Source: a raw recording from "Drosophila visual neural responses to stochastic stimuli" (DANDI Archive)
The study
The authors alter ion channel expression, or block synaptic output, in single neuron types of the fly motion-detection circuit, and image the direction-selective T4 (light edges) and T5 (dark edges) cells in the optic lobe of living flies viewing visual stimuli. They ask how the timing of excitatory and inhibitory inputs relates to speed tuning.

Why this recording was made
It is one of many and was not chosen for what it shows; it may be uneventful. By its label (T4T5_GC6f_Mi1) it is a genetic control, a female with the Mi1 driver and no manipulation. T4 and T5 express GCaMP6f (brighter when calcium rises); two-photon, 930 nm excitation. Left: fluorescence, fixed contrast. Right: dF/F against each pixel's 25th percentile in this clip, black -48.0% to white +427.2%. The clip covers 0 to 59.69 s in 195 frames, about 0.31 s apart, each averaging 4 raw frames (raw frames 1-780 of 11199; 13 Hz assumed, though the series header says 3 Hz). Smoothed by 1 px, enlarged 2x. Frames appear already motion-corrected, so black margins and jumps may occur; bleaching is uncorrected. Horizontal stripes or uniform flicker are probably stray stimulus light. The stimulus shown and its times are not stored; scale is unknown; orientation may be rotated or mirrored.

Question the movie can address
Does fluorescence change in the imaged T4 and T5 neurons during this minute, and if so where, when and how strongly?

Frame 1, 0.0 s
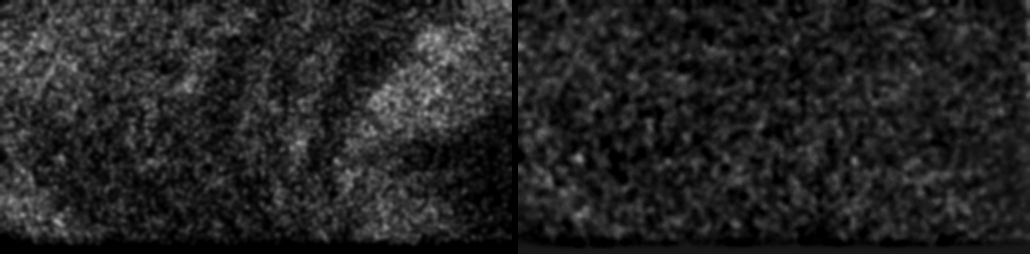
T4 and T5 neurons turn the moving image on the fly's eye into directional signals. T4 dendrites in medulla layer 10 gather inputs about light edges, and T5 dendrites in the lobula do the same for dark edges. Both send axons to the lobula plate, where four layers each receive cells tuned to one of four directions. In other work, Mi1 supplies T4 with fast excitation, while slower inhibitory inputs help suppress motion the wrong way [PMC7069908], so input timing could help set the preferred speed. This fly carries the Mi1 driver without a manipulation, so its T4 and T5 cells should show the intact circuit. GCaMP6f reports their calcium, which rises as synaptic input depolarizes them and opens voltage-gated channels.

In this first frame no column or layer stands out: the dF/F panel holds only fine grain, which looks like photon noise rather than active terminals. Resting GCaMP outlines a dense band on one side, a broad, dim, stranded neuropil next to it across a dark gap, a patch of oblique parallel fibres beyond the strands, and a bright corner neuropil. In other work, T4 and T5 cell bodies lie in the cortex beside lobula plate layer 4, while layer 1 abuts the inner chiasm where their axons branch [PMC4496578]. The dense band is therefore probably cell bodies, the strands lobula plate layers and the oblique fibres chiasm, but no marker confirms this.

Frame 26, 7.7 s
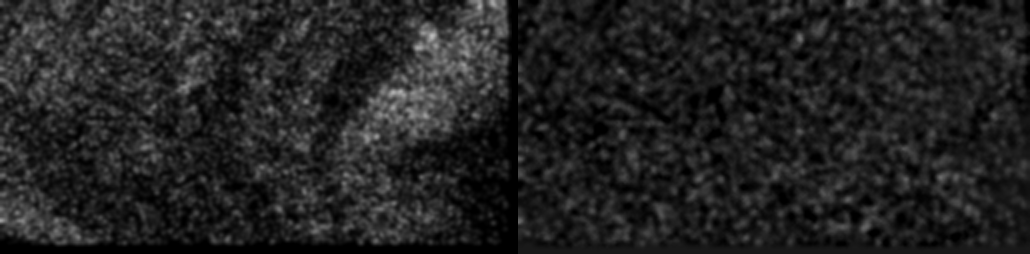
T4/T5 calcium starts slightly raised in one place, the field of oblique parallel fibres, and settles to rest over about five seconds. At 0.3 s those fibres stand roughly 60 to 85% above their later baseline, with the forked area next to them raised about 50%, and both decline steadily. The strands and the dense band do not share this decay, so bleaching of the whole field is an unlikely cause. The cells may be recovering from an input that arrived as scanning or the display began, but its source is not recorded. From about 6 s no layer or group of columns brightens and then decays as a calcium transient should.

Such quiet fits cells that, in other work, respond weakly to a steady scene: without moving edges, excitation and inhibition do not arrive in the sequence that depolarizes them enough to open calcium channels. The cell-free space beside the dense band supports a steady scene, because its background, which probably carries stray display light, stays low and flat. The fly is therefore probably viewing an unchanging, dark screen, although weak responses in a few columns could be hidden by noise.

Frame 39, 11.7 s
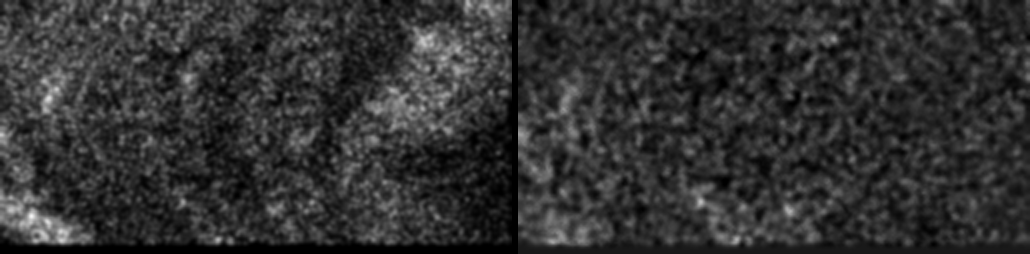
Small groups of T4/T5 processes now raise their calcium, ending the quiet period just as the screen probably starts to brighten. The background in the cell-free space begins rising near 8.5 s, so the likely drive is light entering the scene, which should favour T4. Near 8.9 s, faint patches brighten in the middle of the dim strands. The corner neuropil peaks at 9.5 s, nearly doubled, then partly falls back. By 9.8 s a thin forked process beside the oblique fibres lights up, with small spots in the strands. The fork stays raised through 11.1 s, reaching roughly +200% dF/F, and is weaker at 11.7 s, when the corner and scattered patches along the lower margin brighten. The large dense band keeps a constant calcium signal once stray light is allowed for.

The fork keeps its shape across several frames while the dense band holds its place, so calcium entry is likelier than noise or tissue movement. GCaMP6f usually decays within about a second, so its persistence suggests sustained input. Different sites responding at different times would fit an edge or pattern crossing neighbouring receptive fields. Brightening alone does not prove motion, however, and whether the fork is axon or dendrite is unresolved.

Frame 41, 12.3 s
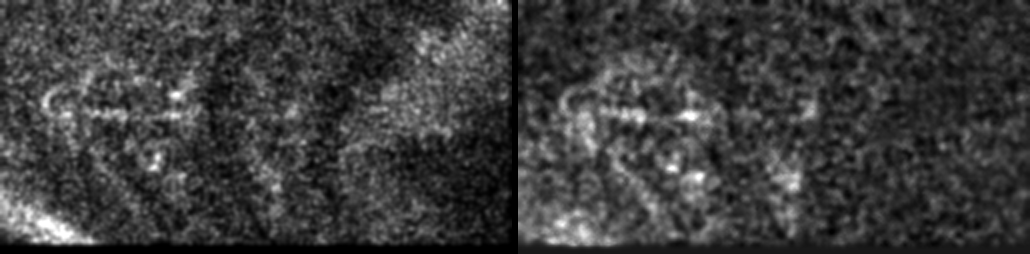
Calcium rises in many T4/T5 processes within about 0.6 s, a broader recruitment than the earlier fork, while the background light climbs again. At 12.0 s two clusters near the lower margin brighten, along with a small hooked process and a faint straight line. By 12.3 s that line has become a straight, beaded neurite, and an oblique strand and several compact spots join it, with the brightest approaching several hundred percent dF/F. The corner neuropil reaches its peak at nearly three times its resting signal, while the large dense band adds nothing beyond the stray light.

The active clusters lie farther from the lower margin at 12.3 s than at 11.7 s. As neighbouring columns view neighbouring points in space, this could be a light edge crossing successive receptive fields, with each cell depolarizing in turn. The beads are probably varicosities, where thicker membrane swellings hold more GCaMP and perhaps more calcium channels. The neurite's confined, beaded form argues against stray stimulus light. The corner neuropil's large, simultaneous rise would suit T4 dendrites gathering light-edge input, though its identity and the cells' preferred direction cannot be read here.

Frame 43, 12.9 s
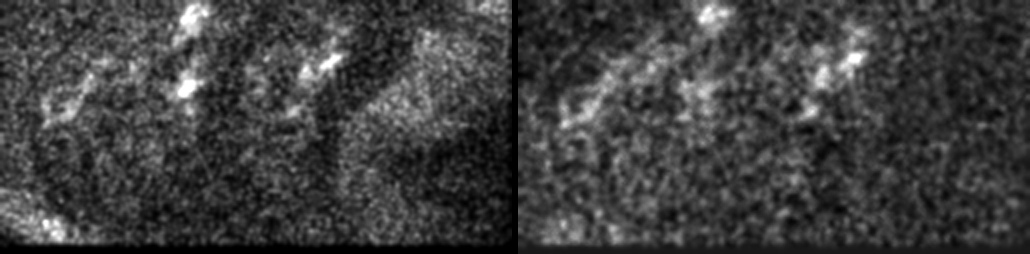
The calcium rise passes from one set of T4/T5 processes to the next, strengthening the case for a stimulus sweeping across neighbouring receptive fields. The beaded neurite is still raised at 12.6 s and falls by about half at 12.9 s, while the clusters nearer the lower margin are lost. Meanwhile, a compact spot in the strand nearer the dense band peaks at 12.6 s, then weakens as two patches farther from that margin light up. A second cluster, in the other strand, becomes active farther out still. The hooked process gives way to an arch and then an oblique strand, so several strands of neuropil advance roughly together.

This would fit parallel retinotopic maps, with successive columns depolarizing and recovering, though their layers cannot be identified. The background light is still rising, so the sweep accompanies brightening and may be a light edge. The fading is as fast as GCaMP6f plausibly allows and needs no other cause. The dense band keeps its outline and fine structure, which argues against large movement. The corner neuropil is also falling, perhaps as its input ends.

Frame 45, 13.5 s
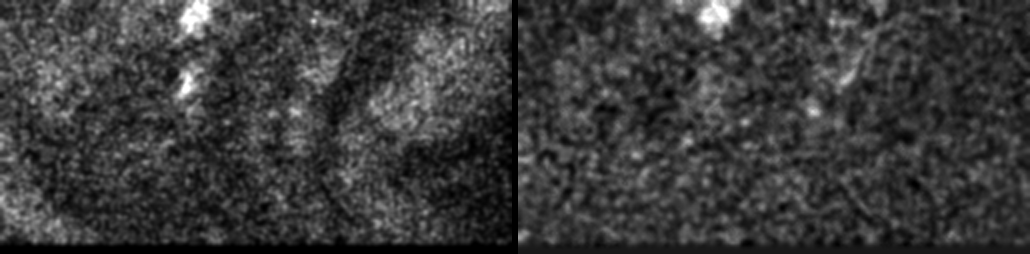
Calcium is now falling in most of the recruited T4/T5 processes, leaving one cluster strongly active at the field's edge, farthest from the lower margin. That cluster peaks at 13.2 s near the top of the dF/F range and is only slightly smaller at 13.5 s. The compact group in the strand nearer the dense band narrows to one strong spot at 13.2 s and has fallen by more than half by 13.5 s. The oblique strand thins, then disappears, and the corner neuropil approaches baseline.

This order extends the progression away from the lower margin, as expected if a stimulus were leaving the receptive fields imaged here. The background light stops climbing at about the same time, so the screen has probably finished brightening. The lasting cluster may be receiving later or stronger input, or may be clearing calcium more slowly.

The spot just below it looks constant in raw fluorescence only because it is clipped at white. Its resting GCaMP signal is roughly twice its surroundings, but its dF/F is still about +200%, so calcium there remains high.

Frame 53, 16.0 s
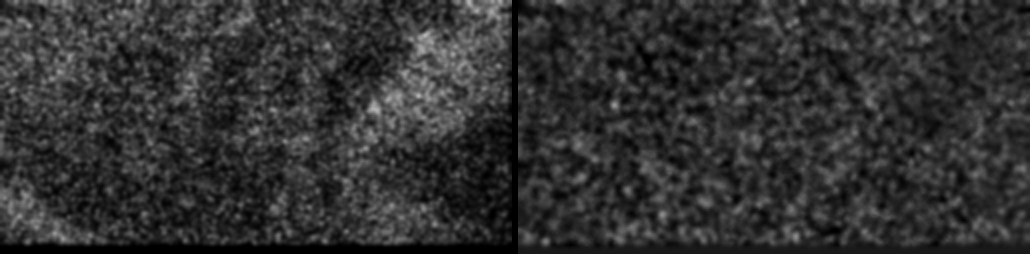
The T4/T5 population finishes its burst and returns close to resting calcium. The cluster farthest from the lower margin falls at 13.8 s, remains raised at 14.5 s, and is nearly lost in the grain by 14.8 s. The spot below it holds about +260% dF/F until 14.2 s, then drops to the background by about 15.7 s. A small site near the gap beside the dense band is raised at 13.5 s, is weaker at 13.8 s, and brightens again from 14.5 to 15.1 s, disappearing by 15.7 s. No new group takes over.

The background light now stays at its higher level, so the scene has probably become uniformly bright and steady rather than dark. The cells' silence under steady light fits circuits that respond to change and motion more than to brightness itself. As synaptic drive ends, they probably repolarize, close their calcium channels and clear calcium. The decline of the edge cluster and the spot over more than a second may be slower than GCaMP6f alone would give, so some input may have lingered.

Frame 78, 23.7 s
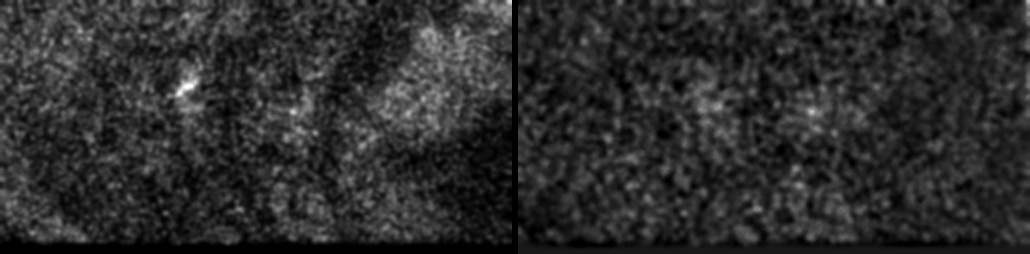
The T4/T5 population rests for about six seconds under a bright, steady background, then a small part of it raises its calcium again as that background starts to fall. No patch stands out through 21.2 s, when the stray light begins to drop. From 21.8 s a compact spot in the middle of the dim strands brightens, and at 22.5 s it and the patch around it are raised by about 200%, with a diffuse patch in the neighbouring strand and a smaller site nearer the lower margin. At 23.7 s both patches remain, weaker, while the dense band adds nothing beyond the stray light.

The response is much weaker and more confined than the earlier burst. It begins with dimming rather than brightening, so T5 cells, which in other work prefer dark edges [PMC7069908], are its likelier source. Two strands active at similar positions could reflect one stimulus region represented in parallel maps, but no sweep is evident yet.

The compact spot holds about twice its surroundings' resting GCaMP, so it looks especially bright in raw fluorescence. Its signal roughly triples over a second while the dense band stays in place, so a calcium rise explains the change better than GCaMP moving into focus.

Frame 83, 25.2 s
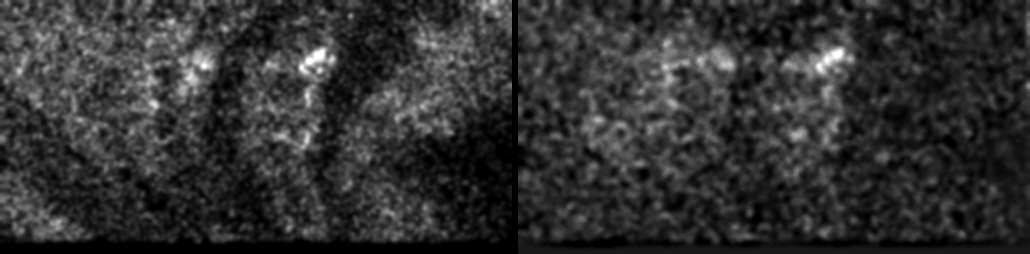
T4/T5 calcium signals strengthen and shift to new sites, so the weak patches at 23.7 s were probably the start of a larger episode. The patch nearer the dense band brightens at 24.0 s, then thin processes closer to the lower margin light up, at 24.3 s in one strand and by 24.6 s in its neighbour. One carries a compact bead, perhaps a varicosity, that is fading by 24.9 s. At 25.2 s, clusters farther from that margin brighten in both strands, strongest beside the gap next to the dense band. The field of oblique fibres also brightens as a whole, by about 60%, giving it a sharp lower border.

The background light drops steeply in the same second and a half, so a dark edge driving T5 cells is the likeliest cause. The fibres respond more here than during the earlier brightening, which would suit T5 axons running through them, though they are unidentified. The paired positions again fit one stimulus region feeding parallel retinotopic maps. The order runs slightly toward the lower margin, then clearly away, so it is not yet a simple sweep.

The darker gaps follow from the loss of stray light. The dense band moves only slightly, so movement is a minor contributor to these rises.

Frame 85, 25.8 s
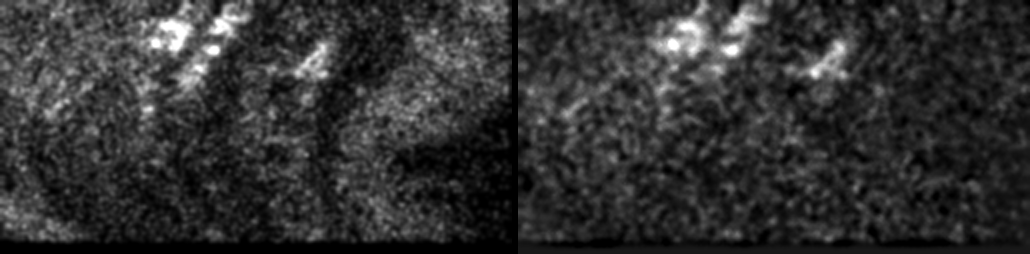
Calcium climbs steeply in T4/T5 processes farther from the lower margin, making this the strongest phase of the second episode. By 25.5 s a ring-like cluster and a nearby compact bead, both faint or absent at 25.2 s, are strongly raised. At 25.8 s they are brighter still, and more swellings join beyond the bead in an oblique row reaching the field's edge. The cluster beside the dense band peaks at 25.5 s, then begins to weaken, and sites nearer the lower margin have faded.

The later part of this episode thus repeats the earlier outward progression, fitting depolarization passing along neighbouring columns, but this time as the background light completes its fall. A dark edge sweeping the same way as the earlier light edge would explain both the order and the different set of sites. The ring and row probably contain varicosities of several terminals. If these strands are lobula plate layers, their overlapping activity suggests input that excites more than one directional subtype, but their identity is unknown.

The dense band changes little, so movement alone is unlikely to explain the rise. The patch below the bead is rich in resting GCaMP, which makes its rise look stronger in raw fluorescence than in dF/F.

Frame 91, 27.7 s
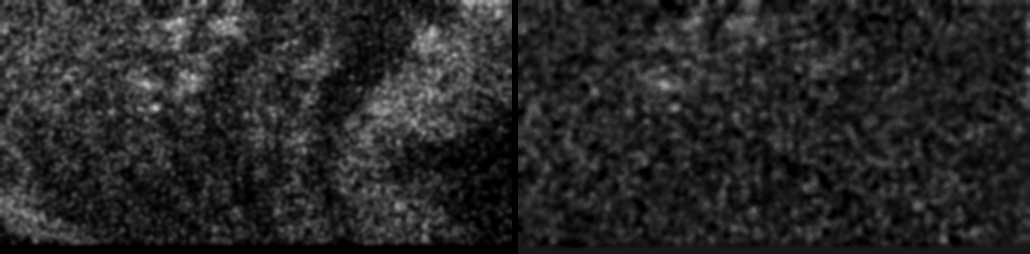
The T4/T5 population is coming out of its second burst, with calcium returning toward rest at different rates in different processes. The ring-like cluster and nearby bead stay strongly raised at 26.2 s, while the cluster beside the dense band thins; by 26.5 s the ring and that cluster have lost roughly 40% of their rise. Swellings at the field's edge decline more slowly, staying clearly raised through 27.4 s and faint at 27.7 s. As in the first episode, the processes farthest from the lower margin are last to recover, which fits depolarization ending there latest as a stimulus leaves, though slower calcium clearance is possible.

Losing about 40% in 0.3 s is within the reach of GCaMP6f once input stops. The dense band keeps its position and texture through this step, so a focus shift is not needed to explain the fall. The background light has reached its low, steady level, so the dark edge has probably passed.

A small site nearer the lower margin is weakly raised from 27.1 to 27.7 s. Its persistence suggests slight renewed input, but it is too faint to call a new sweep.

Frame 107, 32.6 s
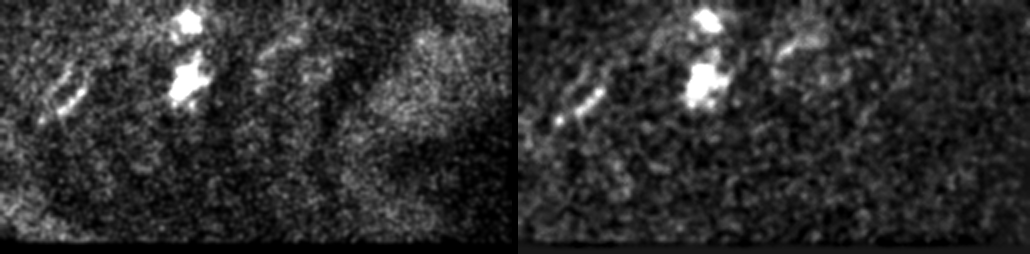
The T4/T5 population recovers fully, rests for about three seconds under a dark, steady background, then produces its strongest calcium rise so far. The last raised sites are lost in the grain by about 28.6 s, and no layer or column stands out through 31.7 s. By 32.3 s two compact clusters in the middle of the dim neuropil are raised, and at 32.6 s they reach the top of the dF/F range, above roughly +400%, so their true peak is hidden. A forked process on the outer side and a weaker oblique strand nearer the dense band rise with them.

The burst begins about when the background light starts to climb again, so a light edge driving T4 is the likeliest cause. The fork, prominent in the first brightening, returns at the same place. Several strands recruited within 0.9 s would fit a strong stimulus driving parallel retinotopic maps together. The much larger rise in one strand could mean its cells are better matched to that motion, or that several terminals lie packed there.

The dense band keeps its brightness and structure and shifts only slightly, so tissue movement cannot account for clusters this bright.

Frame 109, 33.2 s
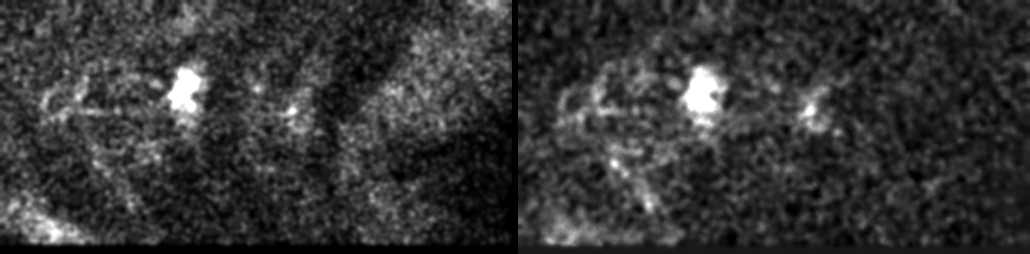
T4/T5 calcium now shifts toward the lower margin, the reverse of the earlier outward progressions, while the background light keeps rising. The cluster farthest from that margin drops by about a third at 32.9 s and nearly three quarters at 33.2 s. The larger cluster next to it peaks at 32.9 s and stays at the top of the dF/F range, but loses its farther lobe and gains a fainter tail on the side toward the margin. In the strand nearer the dense band, the oblique process fades and a compact spot lights up closer to the margin. On the outer side a thin neurite leading toward the margin appears at 32.9 s and strengthens, and the straight neurite and arch seen in the first burst light up again. The corner neuropil more than doubles.

Similar order in several strands fits a light edge crossing the receptive fields the opposite way, depolarizing columns in reverse. The return of the same neurites and of the corner rise during brightening suggests that these belong to T4 cells, with the corner perhaps holding their dendrites. The large cluster's persistence probably reflects continuing input or a very high peak still being cleared, since its top is clipped.

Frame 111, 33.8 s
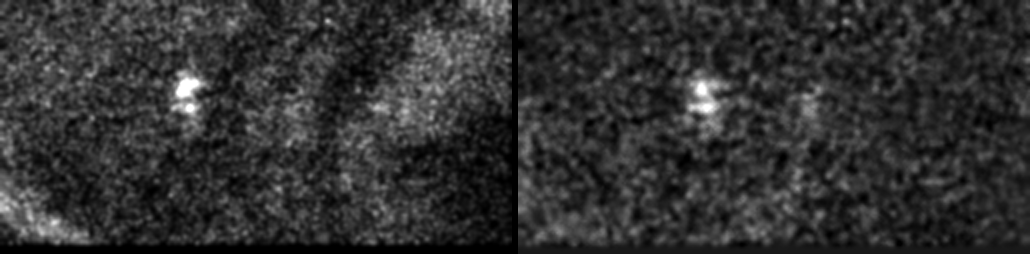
T4/T5 calcium now falls almost everywhere, so this third burst is ending about 1.2 s after its peak was first seen. The thin neurite on the outer side shrinks to a short curved piece at 33.5 s, and by 33.8 s that piece, the fork and the process beside it are lost in the grain. The spot in the strand nearer the dense band fades to a weak patch, and the corner neuropil nears baseline.

The large cluster recovers last. As it drops out of clipping, it resolves into two compact lobes, probably separate terminals or varicosities. Its very high peak alone could explain why it outlasts its neighbours, without continuing input.

No columns closer to the lower margin become active yet. The background light is still climbing, so the stimulus has probably not stopped; its edge may be crossing receptive fields where these cells respond weakly or that lie outside this plane. The shift toward the margin from 32.3 to 33.2 s stands, but it does not continue in this interval. The dense band's texture is unchanged, so the thinnest processes are probably lost through falling calcium.

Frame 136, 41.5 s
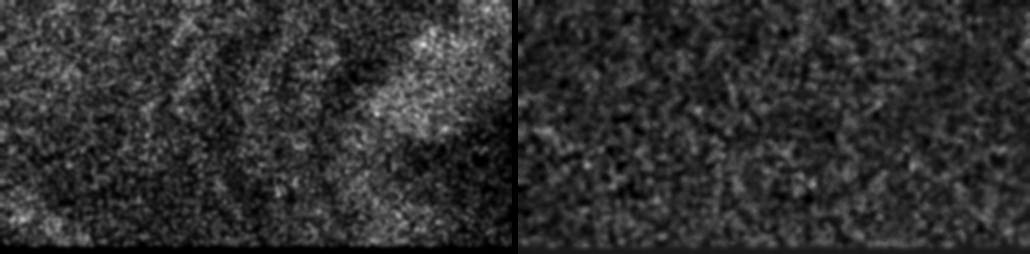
The T4/T5 population recovers from its third burst, shows a second, local response in two strands, then rests. The large cluster is down to a diffuse, modest rise by 35.1 s. At 36.3 s a compact spot in the same strand, closer to the lower margin, is raised together with a patch in the strand nearer the dense band. By 36.9 s that patch is a compact focus at nearly +400% dF/F, as strong as the earlier bursts but far smaller in extent, with the first strand at about half that. By 37.5 s only the focus stands out clearly, both are lost in the grain by 39.1 s, and nothing stands out through 41.5 s.

The background light climbs until about 37 s and then stays high, so this response falls at the end of the same brightening rather than after the stimulus. Its sites lie closer to the margin than the earlier ones, as a light edge still travelling that way would give. Matching positions in the two strands again fit one small stimulus region driving parallel maps, with the second strand responding more. The focus holds its place for over a second, so synaptic input is likelier than noise.

The quiet that follows, under steady light, again suggests these cells report change rather than brightness.

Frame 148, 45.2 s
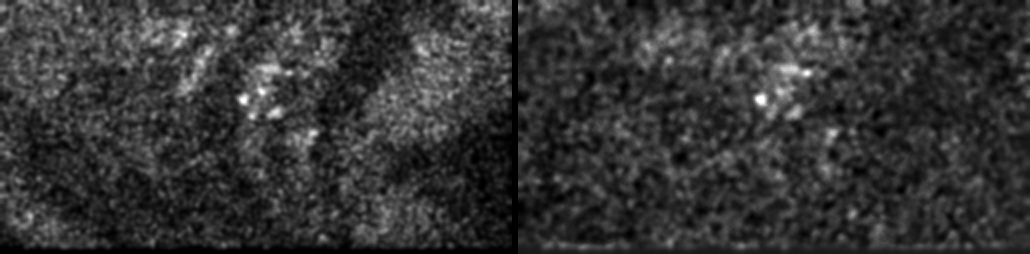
The T4/T5 population rests for about 2.5 more seconds, then begins a fourth burst that moves toward the lower margin as the background light starts to fall. Nothing stands out through 44.0 s. At 44.6 s calcium rises in two neighbouring strands at the field's edge farthest from that margin, by up to about 300% dF/F. The strand nearer the dense band climbs to nearly +390% at 44.9 s. By 45.2 s both edge patches have weakened, while beads and short processes closer to the margin light up in that strand, the brightest at about +360%. A fainter spot appears closer still.

This order fits a dark edge entering where the first two bursts ended and depolarizing columns in reverse, so a T5 source is likely. It is the second burst to follow the start of a dimming, and the first and third accompanied brightening, which supports a stimulus-driven rather than spontaneous origin. The corner neuropil, which rose strongly in both brightening bursts, stays near rest here, as expected if it holds T4 dendrites.

The oblique process in the outer strand is rich in resting GCaMP but is also raised about 200%, so it takes part in the burst. The wider-looking gap reflects the loss of stray light.

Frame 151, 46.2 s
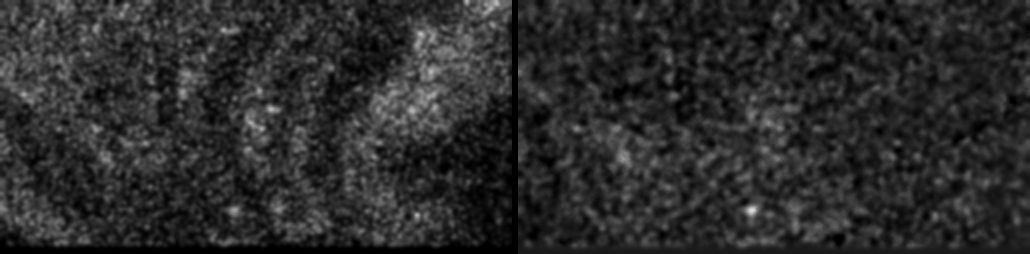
The fourth burst in the T4/T5 population carries on toward the lower margin while fading, which strengthens the case for a sweep opposite to the first two. In the strand nearer the dense band, the bright beads weaken step by step, losing about a quarter of their rise by 45.5 s and nearly half by 45.8 s, as activity settles in a diffuse patch slightly closer to the margin. At 46.2 s a compact spot much closer still dominates, having been only faint a frame earlier. On the outer side, oblique and then branched neurites are moderately raised at 45.5 and 45.8 s, then fade to a weak patch. The background light keeps falling throughout.

This order fits columns depolarizing one after another as a dark edge crosses their receptive fields, each repolarizing behind it. Similar timing in the outer neurites would suit a parallel map.

The beads' decline is no faster than GCaMP6f allows, and the dense band keeps its position and texture. The darkening gaps come from the loss of stray light, so a focus shift is not needed. A thin process seen only at 45.5 s, crossing between strands, may be an axon briefly active, though one frame cannot show this.

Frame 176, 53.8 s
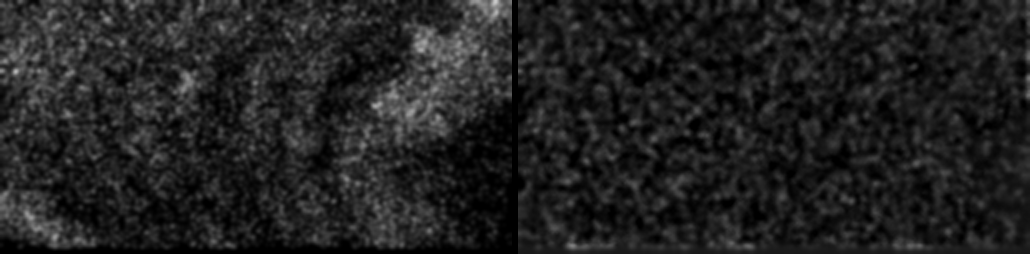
The T4/T5 population continues with smaller, separate calcium rises while the background light finishes falling, then rests from about 51.4 s. At 46.8 s a branched neurite on the outer side rises to about +270% dF/F, with beads farther back in the strand nearer the dense band. The compact spot near the lower margin is gone by then. At 47.4 s a short hooked process with a bright bead remains in that strand. From 49.2 to 49.8 s a compact spot lights up close to the lower margin, peaking at 49.5 s at about +320% beside a second site at the margin itself, with a thin oblique neurite on the outer side.

The active site jumps back toward mid-strand before reappearing closer to the margin than before. The later spots could be the last columns reached by the same dark edge, and the hooked process a separate or delayed input to a few columns. The beads persist over several frames from 46.5 s and the spot over three, so calcium rises are likelier than processes passing through focus. The oblique neurite at the outer edge at 48.6 s shows little dF/F.

The return to baseline under a dark, steady background suggests that no strong motion input now reaches these cells.

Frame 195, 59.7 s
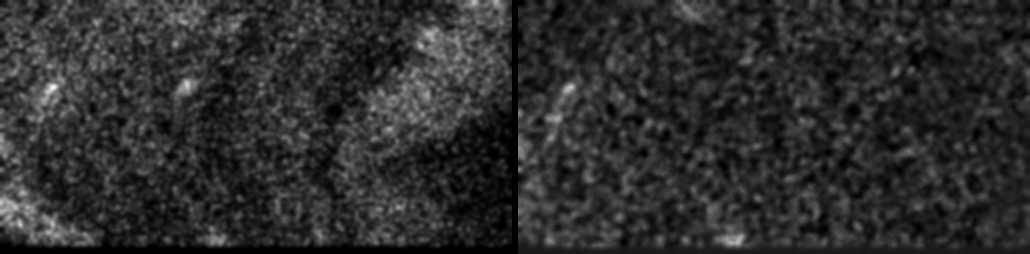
The T4/T5 population stays near resting calcium until about 56.6 s, then a few processes rise as the clip ends. The background light in the cell-free space begins climbing at about that time. At 57.8 s a thin oblique neurite on the outer side, in the forked area, is raised, and it is fainter at 58.8 s. The corner neuropil rises by about 50% near 58.2 s and by about 70% at the end. By 59.7 s a steeper, beaded process stands out on the outer side at roughly +200% dF/F, with small patches at the lower margin and at the opposite field edge. The dense band adds nothing beyond the stray light.

This repeats the opening of the first burst, when the fork and corner rose within about a second of the screen starting to brighten. A new light edge may therefore be starting a fifth burst, with T4 cells responding first. These rises are still weaker than the earlier peaks, however, and no sweep is seen before the clip ends. The bright spot in mid-neuropil is rich in resting GCaMP and shows only a modest dF/F.

